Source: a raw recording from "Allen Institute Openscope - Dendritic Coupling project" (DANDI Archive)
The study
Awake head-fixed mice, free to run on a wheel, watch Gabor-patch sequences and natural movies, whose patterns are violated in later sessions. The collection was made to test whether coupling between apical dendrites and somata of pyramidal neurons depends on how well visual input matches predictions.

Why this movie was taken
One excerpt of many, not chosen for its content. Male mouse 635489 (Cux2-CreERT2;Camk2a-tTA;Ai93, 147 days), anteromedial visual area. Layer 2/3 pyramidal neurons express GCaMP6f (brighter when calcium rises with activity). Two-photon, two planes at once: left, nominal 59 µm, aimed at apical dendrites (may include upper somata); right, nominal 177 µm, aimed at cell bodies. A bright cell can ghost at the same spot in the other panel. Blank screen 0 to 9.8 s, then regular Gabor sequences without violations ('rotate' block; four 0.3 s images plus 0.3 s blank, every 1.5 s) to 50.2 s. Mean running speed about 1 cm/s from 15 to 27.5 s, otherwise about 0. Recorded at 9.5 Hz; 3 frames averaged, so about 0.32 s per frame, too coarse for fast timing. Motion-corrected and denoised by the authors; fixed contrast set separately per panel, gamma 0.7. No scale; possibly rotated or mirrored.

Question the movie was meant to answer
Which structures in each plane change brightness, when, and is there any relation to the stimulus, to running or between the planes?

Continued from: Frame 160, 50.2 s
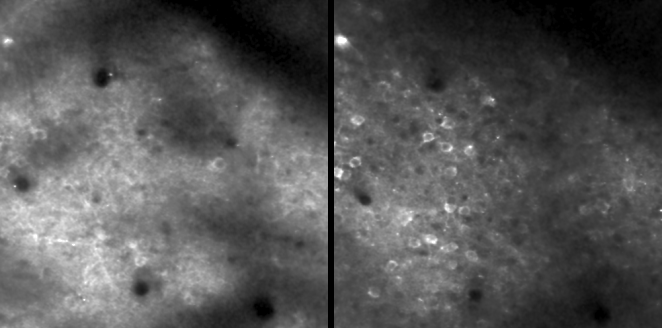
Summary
Layer 2/3 pyramidal neurons combine local input with feedback arriving on apical branches. When they spike or their dendrites depolarize, calcium enters and GCaMP6f brightens, then dims as calcium is cleared. Here activity was sparse: most ringed somata held steady while individual cells and branches took turns. A deep edge neuron and its process flared on the blank screen (1.6, 5.7 and 7.6 s) and repeatedly afterwards. In the shallow plane, a branched neuron flared at 8.2 and 13.3 s. Another dendritic tree was active from about 15 s, overlapping running, and faded by 28 s; it fired again at 35 to 37 s with the mouse still. From 36.3 to 37.2 s several upper somata, these branches and the edge neuron were active in staggered overlap, while the neuropil of both planes rose by about 4 to 6% of the raw signal. A second cluster at 42.9 to 44.5 s reused some of these structures and added another upper soma and deep somata. A smaller upper-layer event came at 48.0 s. Each cluster faded within a few seconds, probably as spiking stopped.

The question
The movie answers this partly. Which structures changed, and when, is fairly clear: shallow dendrites (8.2, 13.3, 15 to 26, 35.3 to 36.9 s), upper somata (36.3 to 37.2, 42.9 to 43.9, 48.0 s) and deep somata (15.5 and 17.0, 34.1, 40.1, 43.9 to 44.5, 47.6, 48.9 to 49.2 s), plus the recurring edge neuron. No reliable Gabor response is visible, since events skipped most repeats. Flares did begin more often in the last 0.6 s of a sequence (30 of 49 onsets), but they grouped even more tightly at an unrelated 1.24 s period, so this is only a hint. One overlap of running with dendritic activity cannot settle a running effect, and the same dendrite was also active at rest. Between planes, a faint ring above one deep soma looks like a ghost, but the compact or elongated shallow spots above the edge neuron and some other deep somata do not copy the cell bodies and may be their dendrites. None was traced to its soma, so coupling is unanswered. With no violations shown, prediction effects are untested.

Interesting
1. The ringed structure near the shallow field's edge, a steep shallow limb and the deep edge neuron were co-active near 36.5 s and again near 44 s, both times with a neuropil rise; the bright upper soma near the lower vessel was a different cell each time. Shared input is plausible, but the number of near-simultaneous flares was not clearly above shuffled chance (p about 0.12). Abnormal synchronous events, reported in 1 of 7 mice of this genotype [PMC5604087], are a less likely alternative. Confidence is moderate for the recurrence, low for the cause. Test: compare co-activity and neuropil with time-shuffled traces over the whole session, including pupil size.

2. Several of the edge neuron's stronger flares (about 29.3, 36.6, 44.2 and 48.9 s) fell on or near brief neuropil rises. It may follow slow fluctuations in brain state, although other flares came without a clear rise. Confidence is low. Test: crosstalk-corrected correlation of this cell with neuropil and pupil over long blank and stimulus periods.

3. Compact shallow spots brightened above deep somata (edge neuron, 34.1, 44.2 and 49.2 s), at about 20 to 45% of the somatic peak, whereas most deep structures left about 5%. They could be ascending apical dendrites driven with their somata. Confidence is low to moderate, because bleed-through may vary and many somata were saturated. Test: a stack between the planes to trace each dendrite, with measured crosstalk subtracted.

4. In the shallow tree the outer limb brightened before the inner segment twice, at 20 to 22 s while running and at 36 to 37 s at rest. This could mean branch-specific calcium entry or two overlapping dendrites. Confidence is moderate for the order, low for the cause. Test: fast volumetric imaging with a calcium-independent structural marker.

